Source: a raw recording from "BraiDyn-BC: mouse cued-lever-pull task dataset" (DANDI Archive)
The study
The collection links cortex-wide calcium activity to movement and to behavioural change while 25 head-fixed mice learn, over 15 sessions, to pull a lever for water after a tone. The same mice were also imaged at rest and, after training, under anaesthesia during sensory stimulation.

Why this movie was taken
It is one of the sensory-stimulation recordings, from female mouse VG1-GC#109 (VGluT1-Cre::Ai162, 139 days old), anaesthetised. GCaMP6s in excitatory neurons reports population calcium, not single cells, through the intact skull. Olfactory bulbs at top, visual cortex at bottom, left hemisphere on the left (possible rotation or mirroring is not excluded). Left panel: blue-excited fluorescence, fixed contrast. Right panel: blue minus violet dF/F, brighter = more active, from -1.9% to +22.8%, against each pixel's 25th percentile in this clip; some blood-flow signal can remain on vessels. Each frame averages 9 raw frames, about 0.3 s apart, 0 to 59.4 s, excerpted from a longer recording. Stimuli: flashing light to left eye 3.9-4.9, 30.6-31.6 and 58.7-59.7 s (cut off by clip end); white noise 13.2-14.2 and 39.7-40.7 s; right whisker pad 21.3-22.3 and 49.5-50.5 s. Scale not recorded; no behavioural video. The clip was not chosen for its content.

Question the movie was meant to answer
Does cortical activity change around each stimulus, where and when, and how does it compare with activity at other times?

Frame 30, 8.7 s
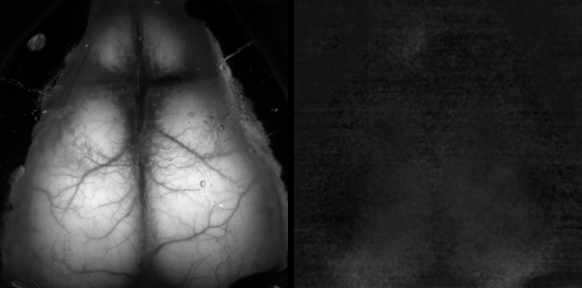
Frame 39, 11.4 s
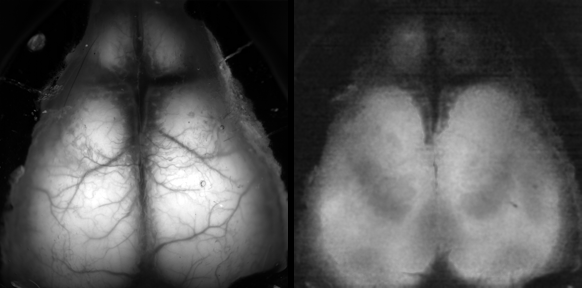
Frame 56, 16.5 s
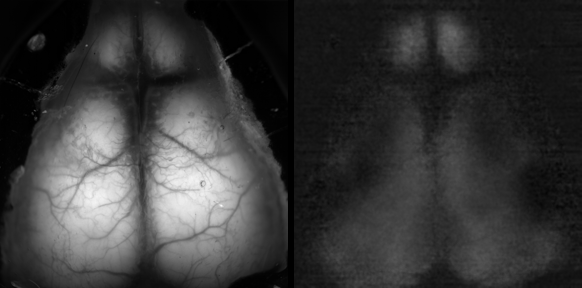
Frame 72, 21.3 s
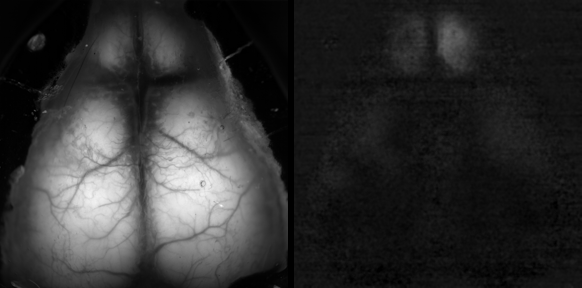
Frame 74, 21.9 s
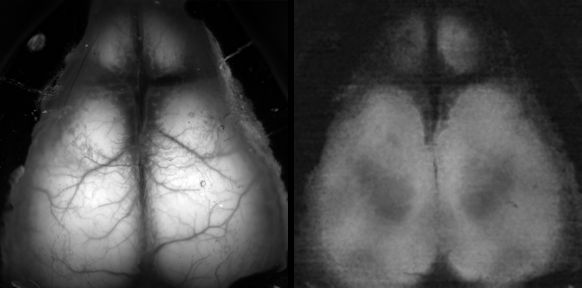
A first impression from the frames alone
A hidden cycle of about 2-3 s may link full up states, failed starts and frontolateral rebounds, with stimulus-period events falling on it. The notes treat full events, failed starts and rebounds separately. Pooled, their onsets are about 2.7, 5.1, 7.8, 10.5, 13.5, 15.9, 18.9, 21.3, 23.7, 27.3, 29.4, 33.0, 35.1, 36.6, 38.4, 40.8, 44.1, 46.5, 48.9, 51.0, 55.5, 57.6 and 59.1 s. Most intervals are 2.1-3.0 s, with a few from 1.5 to 4.5 s. Cortex that looks silent for many seconds may therefore still be attempting to activate on most cycles, with recovery deciding whether an attempt spreads. The events near flash 1 (5.1 s), noise 1 (13.5 s) and whisker 1 (21.3 s) come about one interval after the previous attempt, which weakens simple triggering. Slow oscillation under anaesthesia is established; the idea that one rhythm links aborted and full events with shifting origins is inference. A refractory period plus my own event picking could create apparent regularity.

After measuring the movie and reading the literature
Frequent frontal flares, but no proven hidden rhythm
In one anaesthetised mouse the front-and-side cortex flared 22 times in a minute, 10 of them without the back of the brain, but these flares showed no proven 2-3 s beat, and pooled over four clips sensory stimuli were followed by a wave far more often than chance.

First, what is missing: neither 30 Hz onsets, the full recording, stimulus-free sessions nor phase resetting could be tested. In the main clip alone, stimulus locking is 3 of 7 (p = 0.09), or 4 of 7 with a wave at the clip edge.

Under anaesthesia this cortex alternates between silence and large waves. The reader placed full waves, failed starts and frontolateral flares on one hidden 2-3 s cycle, with stimuli merely falling on it.

The flares are real: sharp, bilateral, seen in frames and in blue fluorescence alone (correlation 0.989). Frontolateral cortex activates 22 times a minute against 10 for visual cortex, and 10 of the 22 lack posterior onsets; counts hold over thresholds. In the same mouse a day earlier 7 of 27 are frontolateral-only, in the other two mice 3 of 20 and 0 of 25, and awake 1 of 58. The 'rebound' idea fails: intervals after global events are shorter only here (p = 0.04), not in two other clips.

The cycle is not shown. The reader's tidy intervals (CV 0.28) arise 5-7% of the time from random events with a 1.5 s dead time, and the list omits an event at 4.2 s. Automatic frontolateral intervals have CV 0.40: compatible with that dead time (p about 0.5), but not comfortably with 0.9 s (p about 0.02). Frame averaging and detection can make regularity: random events put through them fall to CV 0.53 at matched count, though only 5% reach 0.40. So some dead time or mild rhythm remains likely. Onsets hold phase to no period; a simulated clock with 0.3 s jitter is caught 82% of the time, with 0.45 s only 43%. A loose clock is not excluded: 2.76 s recurs as best period and medial cortex gave p = 0.03 of six regions.

Pooled over four clips, 16 of 24 stimuli have a visual-cortex wave within 0.75 s against 6.5 by chance; including the edge wave, 17 of 24 against 6.4 for times matched for delay since the last wave. By clip: 3/7, 5/6, 5/6, 3/5, significant in two. Late stimuli met one in 15 of 16, early ones in 2 of 8, at a cut chosen afterwards. This speaks against stimuli being bystanders; recovery as the limit is inferred.

The source passages describe only evoked maps. The nearest paper opened reports global then locally restricted waves in rats, attributed to lost excitability or adaptation. Only the frontolateral form is new, in 2 of 3 mice.

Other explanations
(1) One hidden 2-3 s rhythm with stimuli merely falling on it. For: 15 of 22 picked intervals are 2.1-3.0 s; best period is repeatedly 2.76 s; medial cortex p = 0.03; main-clip stimulus locking alone is not significant. Against: no phase-keeping in FL or pooled onsets, no autocorrelation peak, pooled stimulus locking far above matched chance. A clock with jitter of 0.45 s or more would often be missed. About 10%.
(2) A separate, faster FL oscillator interrupted by global waves. For: 22 FL against 10 visual events, CV at the 5% edge of random. Against: no phase-keeping, no spectral line in 60 s. About 12%.
(3) Artefact of motion, violet subtraction or clipping. For: floor clipping to 13% of pixels. Against: present in blue alone, bilateral, localised. About 1%.
(4) Picking, averaging and the detector. Contributes to apparent regularity: they cut the CV of random events from about 1 to 0.53, and the reader's list (0.28) is tidier than automatic ones (0.31-0.55). Not sufficient alone for FL. About 2% as the whole explanation.

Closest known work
Nearest: PMC7835516 (opened, passages): wide-field calcium imaging in isoflurane rats; shifting focal onsets, first wave of a burst global, later ones can stay local, attributed to lost excitability or adaptation. Same: local and global waves, bilateral mirror patterns, recovery limit. Differs: rat, burst suppression, 0.42 s inter-wave intervals, not frontolateral. Left as new: only the bilateral frontolateral-only events and their count under this anaesthetic mix, in 2 of 3 mice.
PMC8790481 (opened, passages): human whole-brain model; adaptation gives local oscillations more frequent than global ones, near-exponential state durations. Differs: model, mainly up-to-down regime.
PMC5401891 (opened, passages): mouse voltage imaging under pentobarbital; global waves above 50% of area, local-global continuum. Differs: 2.35 Hz, local events not analysed for intervals.
PMC10011502 (opened, passages): wide-field GCaMP6f under ketamine/xylazine, inter-wave interval distributions, adaptation model. Differs: one hemisphere, 0.25-5 Hz.
PMC7900541 (opened, passages): variable Up/Down durations in ketamine/medetomidine anaesthesia and sleep. Differs: LFP.
Not opened: PMC9722264, PMC5658067, PMC7189682 (abstracts only). Kuroki 2018 did not come up in the search.

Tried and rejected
Could not be run: raw 30 Hz onsets, the full 15 min recording, stimulus-free anaesthetised sessions, phase-resetting; the clip is a 60 s excerpt at 0.3 s per frame, which blurs order and merges events closer than about 0.7 s.
Rejected: the rebound idea (p = 0.04, 0.16, 0.96). First two detection scripts failed on an indexing error; only the arithmetic on the reader's list in a check is used. Thresholds gave 19-32 pooled events. Full waves alone: CV 0.49, p = 0.17, no clock (p = 0.29); that filter dated one wave at 2.1 s and missed the 59.1 s edge wave. FL spectrum spreads over 0.27-0.40 Hz without a single line. Contralateral-minus-ipsilateral visual responses exceeded the trace's own 99th percentile in 2 of 10 flashes, the second (9.72 against 9.7 after rounding) only marginally; not used.

